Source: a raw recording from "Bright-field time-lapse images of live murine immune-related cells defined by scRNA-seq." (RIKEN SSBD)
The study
The depositors filmed single live mouse cells in bright field, isolated each with an automated cell picker and assigned its type by single-cell RNA sequencing. One set covers three cell lines (T cell, leukemia, hematopoietic progenitor); the other covers primary peripheral blood mononuclear cells (CD4+ T, CD8+ T and B cells).

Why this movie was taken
It is one of many recordings that pair a cell's label-free appearance over time with its sequenced type, and was not chosen for any event. The central cell is a primary CD8+ T cell; any other cell in view is of unknown type. Single greyscale panel, Nikon Ti2-E inverted microscope, 20x objective, one focal plane. There is no reporter: brightness is optical contrast and depends on focus. 30 frames, 1 min apart, 0 to 29 min. The field is 32 x 32 µm, enlarged from 100 x 100 to 400 x 400 pixels (0.08 µm per pixel as shown), with fixed contrast and no averaging. The crop appears re-centred on the cell in each frame (inferred), so travel cannot be read from position, and neighbours or debris may shift because the crop moves. No treatment, stimulus or control is recorded; medium, temperature and substrate are unknown.

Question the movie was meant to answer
What do the outline, size and internal texture of this cell look like over 29 minutes, and do they change?

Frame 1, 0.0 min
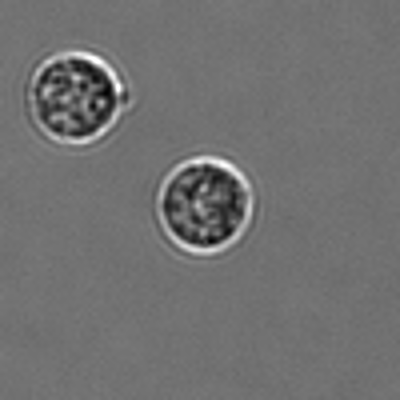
The central CD8+ T cell is resting as a smooth sphere, the form a lymphocyte takes when cortical actomyosin tension outweighs any protrusion or adhesion. Its even, unbroken rim is about 7.2 µm across at its brightest crest, or 6.5 to 8.1 µm between its inner and outer edges. A 7.2 µm sphere holds about 195 µm³, close to the roughly 210 µm³ measured for fresh human blood T cells (PMC10225623), so it fits a small, unactivated lymphocyte, though size alone cannot establish naive status.

In such cells the nucleus, packed with clumped heterochromatin, fills most of the volume and leaves a thin shell of cytoplasm with a few mitochondria. The mottled interior therefore probably comes largely from chromatin, with organelles overlapping it, but without a label the nuclear boundary cannot be drawn and the pattern also depends on focus.

In other work, most human T cells are spherical without chemokine and polarise once it is added (PMC3619129). No such cue is recorded here, so the recording asks whether an apparently unstimulated cell keeps its shape, size and texture for half an hour.

At this moment it shows no lamellipodium, uropod or bleb. The neighbour, about 13.5 µm away, starts a separate recording of this same field, where it is labelled a B cell. It is similarly round, about 7.0 µm across, but carries a submicron-to-micron knob on its edge, either a small bleb or microvillus-like protrusion or an adhering particle.

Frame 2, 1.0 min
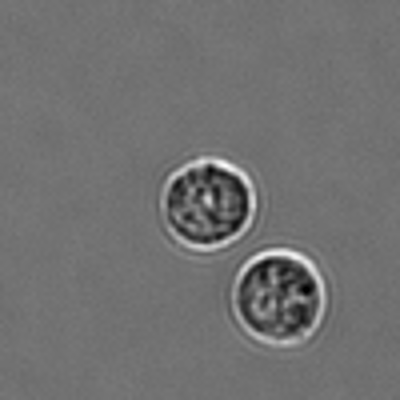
The two lymphocytes are being carried the same way and the neighbour is catching up, and the cell now central is most likely that neighbour rather than the CD8+ T cell. Against the fixed grain of the background, this reading has the CD8+ cell moving about 7 µm and the B-labelled neighbour about 12 µm in broadly the same direction, closing their spacing from 13.5 to 9.4 µm. Without a switch, the neighbour would have moved nearly 21 µm, straight past a cell that was going a different way. Size agrees: the off-centre cell is the slightly larger, at 7.1 against 7.0 µm, as the CD8+ cell was at the start.

So the B-labelled cell is the one whose rim now rises to a shallow, submicron peak beside a slightly flattened stretch. This may be the knob it already carried, turned partly out of profile, although a small surface fold is also possible. It should not be read as a new protrusion on the CD8+ cell, which is still round and unpolarised.

The interior mottling is rearranged in both cells. Chromatin domains in a resting nucleus would not be expected to reorganise this completely in a minute, so rolling of loosely attached cells or a focus shift is more likely than remodelling. Neither cell has a leading edge or uropod, so passive drift, not crawling, probably moved them.

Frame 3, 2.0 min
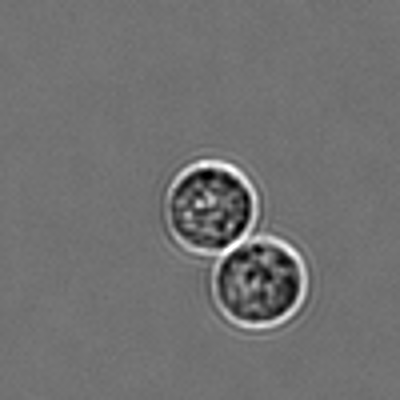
The two cells have come together, and their rims now meet along a short stretch of about 2 µm. Their centres are about 7 µm apart, down from about 9.4 µm, roughly one cell diameter. The overlapping edge contrast hides whether their membranes actually touch. Against the background grain both cells moved the same way, the B-labelled cell, now central, by nearly 8 µm and the CD8+ cell by about 5 µm, so the faster cell caught the slower from behind. Neither has a leading edge or uropod, so crawling has no visible support, and passive drift or rolling of loosely held cells probably closed the gap.

Both cells stay nearly spherical, with at most slight flattening where they meet, as expected if cortical tension still outweighs any adhesion. In other work, T cells are thought to search other cells with microvilli (PMC10036606) and integrins can strengthen contacts, but neither can be resolved here, and one frame cannot show that the pair is bound.

The shallow peak on the B-labelled cell is gone, so it was short-lived or has turned out of profile. Both cells keep their size, while the interior mottling differs again in each, which still fits rotation or a focus shift.

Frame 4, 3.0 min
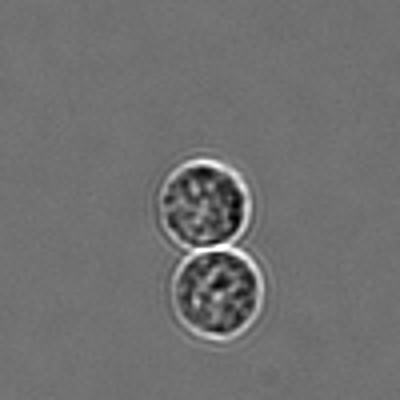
The two cells have stayed together while the axis joining them swung by about 25°. Their centres remain about 7 µm apart, so the pair turned without measurable separation or compression, and re-centring the crop cannot create that rotation. Both cells also kept moving the same way across the background, by roughly 8 µm each, with the B-labelled cell, still central, starting to swing round from the trailing side of the CD8+ cell. A faster cell pressed against a slower one would slide round it in this way without any adhesion, so staying together through the turn does not by itself show binding. Weak adhesion remains possible, and their featureless rims do not show whether either cell rolled.

The shared rim is perhaps slightly longer, at 2 to 3 µm, but the difference is within the blur of the merged edges. Neither cell spreads over the other, as T cells do in other work when forming an activating synapse, so cortical tension probably still dominates.

Both cells keep their size and nearly round outline. The interior mottling does not simply turn with the pair, which favours out-of-plane rolling or a focus change, possibly with some organelle movement.

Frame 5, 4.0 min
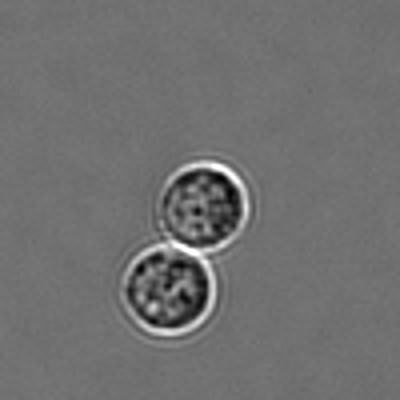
The B-labelled cell, still central, is sliding further round the CD8+ cell: the line joining them has swung by roughly 30° in the same sense as before, yet their centres remain about 7 µm apart. Over this minute the B-labelled cell moved nearly 8 µm across the background and the CD8+ cell about 4.5 µm, broadly the same way, so the turn is what is expected of a faster cell passing a slower one that blocks its path. Lasting contact through two turns is compatible with weak adhesion but does not require it. Neither cell shows a leading edge or uropod, so fluid motion or rolling probably drives the turn.

The contact remains about 2 to 3 µm long and both cells stay round, so the junction is neither spreading nor visibly pulling on either cortex.

The B-labelled cell's rim is now faint and beaded on the flank beside the junction. This might be small surface folds or microvilli near the contact, but the opposite rim is brighter, so tilt, focus or overlapping edge contrast could produce it without any membrane change.

Its mottling has changed again, with a small dark spot near the centre. That could be a chromatin clump or organelle brought into view by rolling or focus, and nothing identifies it.

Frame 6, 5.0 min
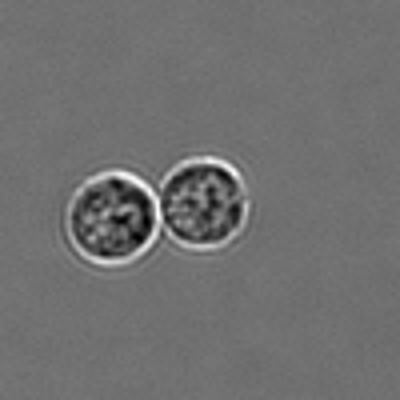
The B-labelled cell, still central, has made its largest swing so far around the CD8+ cell, nearly 60° in a minute, while their centres remain about 7 µm apart. Against the background it moved about 9 µm and the CD8+ cell only about 2 µm, so the central cell is the traveller and the CD8+ cell was almost stationary. The swing is fastest now, when the pair lies side by side across the direction of drift. That is where the speed difference between two cells sliding past each other should turn them most, so passive passing fits well and adhesion is not needed.

The CD8+ cell keeps a hooked pale band beside a dark patch that roughly resembles the previous minute, but the match is loose and cannot show that it failed to turn. Their contact must have shifted along at least one surface, so any adhesion is probably weak and readily remade.

Both cells stay round, with no leading edge, uropod or spreading junction. The B-labelled cell's beaded flank is gone, and a small break now appears in its rim opposite the contact. A shallow fold is possible, but so is a tilt or focus effect. Its mottling differs again, without the isolated central spot.

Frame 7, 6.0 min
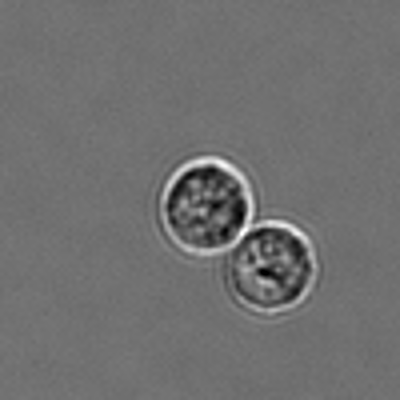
The two cells remain a loose doublet, still about 7 µm apart, but the cell now central is again the CD8+ T cell. Against the background grain, a switch of the crop has both cells continuing their shared drift, the CD8+ cell by about 4 µm and the B-labelled cell by about 8 µm. Without one, a cell would have reversed partly against that drift while the other jumped 11 µm. Size agrees, since the central cell is once more the slightly larger, at 7.1 against 7.0 µm. Any difference from the previous central cell is therefore a difference between two cells, not a change in the CD8+ T cell. Its thicker rim and the slight corner at its top also recall the former off-centre cell, although texture alone identifies these cells poorly.

Matched this way, the B-labelled cell has swung a further 50° or so round the CD8+ cell, in the same sense as before, and now lies well toward its leading side. Its interior has changed to a dark central streak with pale bands, as rolling would produce. The contact must again have shifted along their surfaces, consistent with passive passing or with weak, remakeable contact. Neither cell polarises or spreads.

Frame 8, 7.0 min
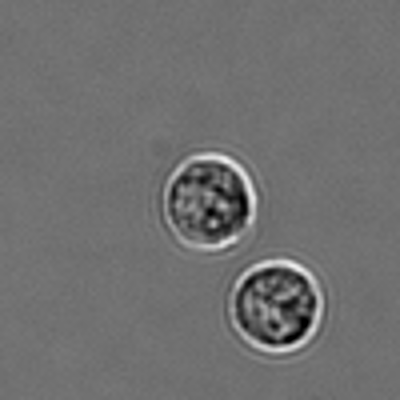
The two cells have come apart: their centres are now about 10 µm apart, up from 7, leaving roughly 2 to 3 µm of clear medium between the rims. The B-labelled cell, which came from behind, has gone half way round the CD8+ cell in five minutes and now lies directly ahead of it along the drift. It moved about 7 µm this minute against about 4 µm for the CD8+ cell, so they parted at about the speed at which they had met. Nothing visibly held them back, which leaves little room for lasting adhesion and favours one cell simply drifting past another. No tether spans the gap, and neither cell is drawn out toward the other or polarised, so flow or rolling probably separated them rather than crawling.

The CD8+ cell, still central, has a faint, stepped rim over about 1.5 µm on the side facing its partner, close to the former junction. A membrane fold left at the contact is possible, but tilt could do the same.

The partner's interior again shows a curved pale band beside a dark patch, but such resemblances recur by chance, and the continuous paths of the two cells show no new switch. Both stay round and similar in size.

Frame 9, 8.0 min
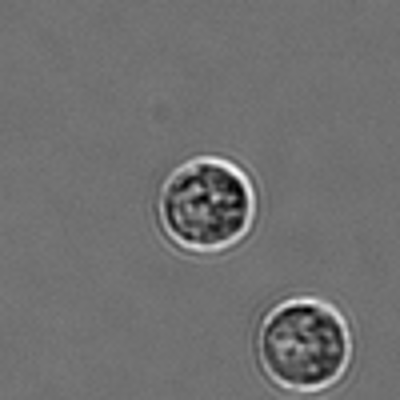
The two cells keep separating along nearly the same line: their centres are now about 13.7 µm apart, up from 10, leaving about 6 µm of medium between the rims. With no remaining contact to push against, and no leading edge, uropod or tether on either cell, passive drift is the likeliest driver. A faint speck nearby keeps its place in the background grain, and against it both cells moved in broadly the same direction, the CD8+ cell by about 3 µm and the B-labelled cell by about 6 µm, as uneven flow or rolling would produce.

The CD8+ cell's rim is again continuous where it was faint and stepped, so any fold there flattened within a minute or turned out of profile. No lasting mark of contact is visible. Both cells remain round and about the same size.

Both interiors are rearranged, and the partner has lost its curved band and dark patch, probably through rolling or a focus change. Texture therefore identifies these cells poorly. Their identities rest instead on their continuous paths, which keep the CD8+ cell at the centre.

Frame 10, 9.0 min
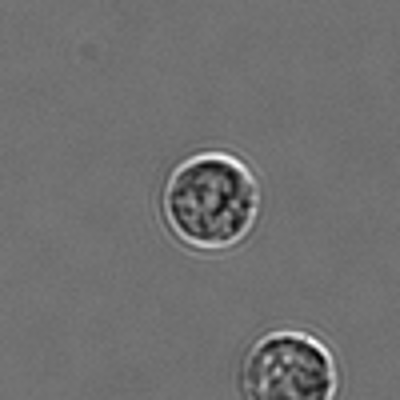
The two cells are still drifting apart, but more slowly: their centres are now about 15.5 µm apart, a gain of about 2 µm compared with about 3 and nearly 4 µm in the previous two minutes. Against the speck, which stays fixed in the background grain, the CD8+ cell travelled about 7.5 µm and its partner nearly 9 µm in broadly similar directions. The gap grew less because the CD8+ cell sped up, not because its partner slowed. That rate is within the range of crawling T cells in other work, but neither cell has the leading edge or uropod expected of one, so shared flow or rolling remains likelier.

The central cell's rim has become faint and stepped again over about 2 µm, on a flank that does not squarely face the partner. Its return without contact weakens my idea of a fold left by the junction. A small persistent surface fold or microvillar cluster rolling in and out of profile would fit, as would tilt. The partner also shows a tiny rim break. The central cell remains round and similar in size.

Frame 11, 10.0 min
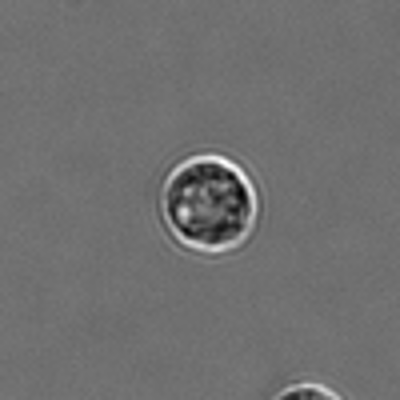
The two cells are still separating, and the slowing I noted at 9 minutes did not last. Their centres are now nearly 20 µm apart, a gain of about 4 µm. Against the fixed background the CD8+ cell moved only about 5 µm this minute, while its partner kept up about 9 µm in much the same direction. The gap is therefore widening because the central cell slowed, perhaps through weaker flow or a brief drag on the substrate. It remains rounded, without a leading edge or uropod.

Its stepped flank is continuous again, while the lower rim is slightly angular. This fits a small fold rolling out of profile, or tilt. A pale spot, about 1 µm across, now lies just inside the opposite flank. It might be a vesicle, lipid droplet or other organelle brought into focus by rolling, but nothing identifies it.

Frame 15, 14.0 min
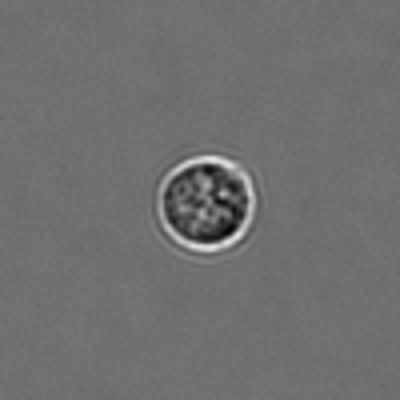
The CD8+ T cell is now alone and still holding the rounded, unpolarised state of a resting lymphocyte. Its partner left the field by 11 minutes and has not returned, so neither cell maintained the encounter, as expected of passive drift or weak contact. The cell keeps travelling: against the fixed background it has covered about 25 µm in four minutes, a little over 6 µm a minute, in the direction it drifted before. It does so without a leading edge or uropod, so it is probably being carried or rolled rather than crawling.

The cell stays about 7.0 to 7.2 µm across at the crest of its rim. A slight taper at one pole at 12 minutes, which made it about 6.9 by 7.4 µm, was gone a minute later, too brief and small to count as polarisation, so cortical tension probably still dominates. A faint step, about 1 µm long, has reappeared in the rim at 14 minutes, with no neighbour in view, which further weakens a contact-made fold. A small surface fold rolling into profile still fits, as does tilt.

The pale spot at 10 minutes was gone by 11, and the mottling differs every minute. Rolling or focus shifts remain likelier than chromatin remodelling, with some organelle movement possible.

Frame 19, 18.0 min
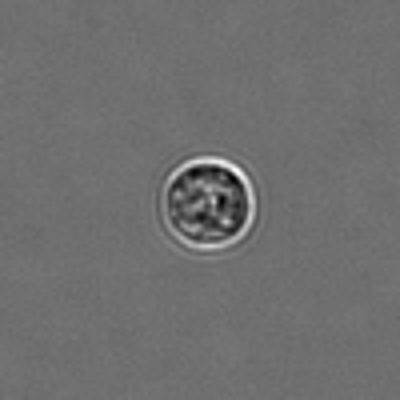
The lone cell remains rounded and unpolarised, with no leading edge, uropod or lasting protrusion. Four more minutes without a partner suggest that cortical tension is holding a stable resting shape, and nothing points to a response to chemokine or antigen. It still drifts at about 6 to 7 µm a minute in much the same direction. The small rim step at 14 minutes was gone by 15 and has not returned, as expected if a small surface fold flattened or turned out of profile.

The rim crest measures about 7.0 µm now, against about 7.2 µm at 14 minutes. The rim has also lost a little contrast, so a focus shift is a simpler explanation than water loss or shrinkage.

Most of the mottling still rearranges every minute, but a dark patch beneath a pale hook beside the centre seems to carry over from 16 to 17 minutes, turned by about 30°. If it is one structure, the cell rolled only moderately in that minute, and by 18 minutes the pattern is no longer recognisable. One such match in so many minutes could still be a chance resemblance.

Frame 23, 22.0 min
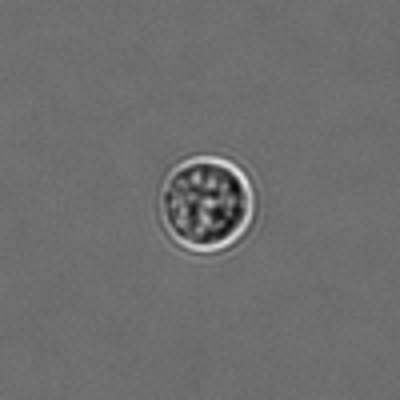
The lone cell is still a rounded, unpolarised lymphocyte, drifting at about 6 µm a minute, but at 19 minutes it briefly showed a distinct internal boundary. A pale, bent band, about 4 to 5 µm long in all, cut off a wedge of the cell beneath a slightly flattened stretch of rim. In other work, lymphocyte nuclei often have an indentation where the centrosome, Golgi and mitochondria gather, so rolling may have brought such a pocket into profile. A surface fold crossing the cell is equally possible, and the flattened rim fits that. By 20 minutes the band was gone.

At 21 minutes the outline was slightly uneven, about 6.8 by 7.1 µm at the rim crest, with a slight shoulder near the previously flattened flank; by 22 it is rounder again, about 7.0 by 7.1 µm. This may be brief cortical flexing or an uneven cell turning, with no sustained shrinkage or front-to-back axis.

The dark flank that stands out from 20 minutes is not new. The same side of the cell has been slightly darker, with a brighter rim, since the start, and the B-labelled cell in its own recording of this field shows the same. Uneven illumination or tilt therefore explains it better than off-centre contents.

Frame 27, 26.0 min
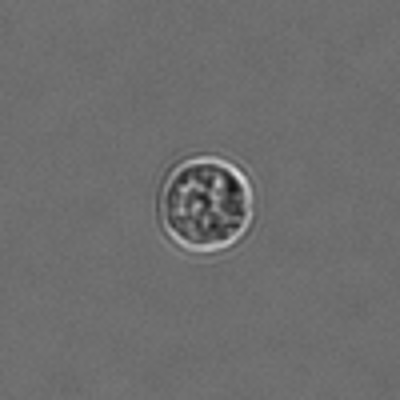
The lone cell is still a resting, rounded lymphocyte. At about 7.0 µm in both axes it matches its 22-minute size within measurement error, so cortical tension and cell volume appear steady, with no sign of spreading or polarising. It is nevertheless moving faster, about 34 µm in the last four minutes against about 26 µm in the four before. A cell that speeds up without a front or rear is probably being carried.

A submicron notch opened in its rim at 23 minutes and was gone by 24, and a fainter break appears on another flank at 26. Small surface folds or microvillar clusters turning into profile would still explain these, as would tilt.

The interior pattern changes every minute, and no structure can be followed. Active rolling is not needed: by my estimate, thermal motion alone could turn a free sphere this size by tens of degrees a minute, less near a surface, and a cell that rolled along at this speed would turn by more than 100° a minute. Either implies weak attachment, though focus shifts and organelle movement may contribute.

Dark patches nevertheless recur on the same flank, notably at 22, 24 and 26 minutes. Off-centre contents should turn with the cell, so uneven illumination or tilt remains the better explanation.

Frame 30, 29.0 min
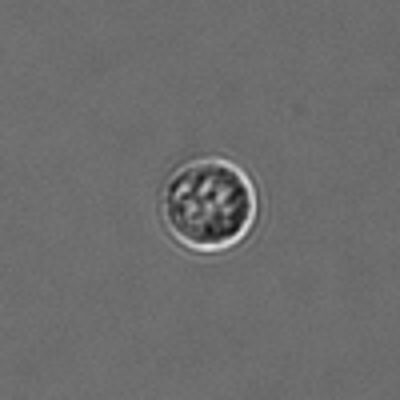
The lone cell ends the recording as it began, a rounded lymphocyte with no front or rear. At about 6.9 by 7.0 µm it matches its 26-minute size within error, so cell volume and cortical tension seem to have held steady. It shows no sustained blebbing, swelling or shrinkage that would suggest dying. It covered nearly 29 µm in the last three minutes, its fastest stretch, still without polarising.

Roundness alone does not prove quiescence, since cool medium or a non-adhesive surface would also keep a T cell round, and half an hour is too short to expect activation growth. Three other CD8+ recordings in this collection, from other plates, show elongated, crawling cells, whereas two B-cell recordings show round, drifting ones. This cell therefore looks more like the B cells, and whether it is quieter than other CD8+ cells or in different conditions is open.

The rim break at 26 minutes had closed by 27. At 28 a short stretch of rim flattened and bent slightly, then was rounder by 29, consistent with another shallow fold turning through profile or a brief cortical flex.

The mottling still rearranges each minute, probably through rolling and focus changes. The same flank stays darker, with a brighter rim, through 27 to 29 minutes, as in the B-labelled cell's own recording at these times, which points to an optical cause over off-centre contents. Outline and size are the stable features here.

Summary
A resting lymphocyte stays round when cortical actomyosin tension outweighs protrusion and adhesion, and at every sampled minute the cells shown fit that state. Against the fixed background grain, their paths show that the crop most likely switched cells twice: it followed the neighbour from 1 to 5 min and returned to the original CD8+ T cell at 6 min. Their slight size difference agrees. The neighbour is labelled a B cell in its own recording of the same field.

Both cells drifted the same way, the B-labelled cell faster. It came from behind, met the CD8+ cell by 2 min, swung half way round it in one sense with centres about 7 µm apart, and left ahead of it by 7 min. The gap was about 14 µm at 8 min, and the partner had left the field by 11 min. They parted about as fast as they met, and neither spread on the other or formed a leading edge, uropod or tether, so passive passing is likelier than a synapse or lasting adhesion.

The CD8+ cell was then alone to 29 min, still drifting at about 5 to 11 µm a minute, with no front or rear. Its rim showed brief steps, notches and flattenings, and at 19 min a pale band crossed its interior. Its mottling, probably mostly chromatin with overlapping organelles, changed almost completely every minute, more plausibly through rolling and focus shifts than remodelling.

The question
The movie largely answers this for outline and size. The outline is nearly circular, with axes usually within a few per cent of each other, and the crest of the rim stays about 7.0 to 7.2 µm across. A fall of about 1 to 2% over the movie goes with a rim losing about a fifth of its contrast, and a round B cell on another plate shows the same small decline, so focus explains it better than shrinkage. Departures from roundness, such as the taper at 12 min and the flattening at 19, 21 and 28 min, are small and brief. The peak at 1 min belongs to the neighbour.

The internal texture is coarse dark and pale mottling. On average it resembles the next minute no better than an unrelated one, but one focal plane cannot separate cell rotation from internal change. A steadily darker flank is probably optical, since the B-labelled cell shows it too.

Frames at 0 and from 6 to 29 min describe the CD8+ cell at the centre; from 1 to 5 min it is the off-centre cell. The paths make this likely, not certain.

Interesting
1. One lymphocyte passed round another in five minutes, swinging fastest when side by side across the drift, and left without delay. Two hard spheres drifting at different speeds would do this, so I am fairly confident that any T cell–B cell adhesion was weak or absent. Integrin blockade and tracer beads to map flow would test it.

2. The cell travelled about 180 µm without polarising. After separating, both cells kept the same heading, and their minute-to-minute steps rose and fell partly together, so shared flow or stage motion is likely, though the B-labelled cell was always faster on average. Three other CD8+ recordings show elongated, crawling cells, whereas two B-cell recordings show round ones. This CD8+ cell may be quieter, or its plate less permissive; chemokine addition and a check of its sequenced identity would help.

3. The mottling lost its pattern within a minute while the outline held. Rolling at the drift speed, or thermal rotation, would be enough; I am moderately sure. Faster imaging with a chromatin dye and z-stacks would separate rolling from organelle movement and focus.

4. Small rim defects came and went, with and without a neighbour, and an internal band appeared at 19 min. These could be membrane folds, microvillar clusters or a nuclear indentation passing through profile. I have low confidence, since tilt could mimic the rim defects. Membrane and nuclear dyes at higher magnification, with and without actin inhibition, would help.

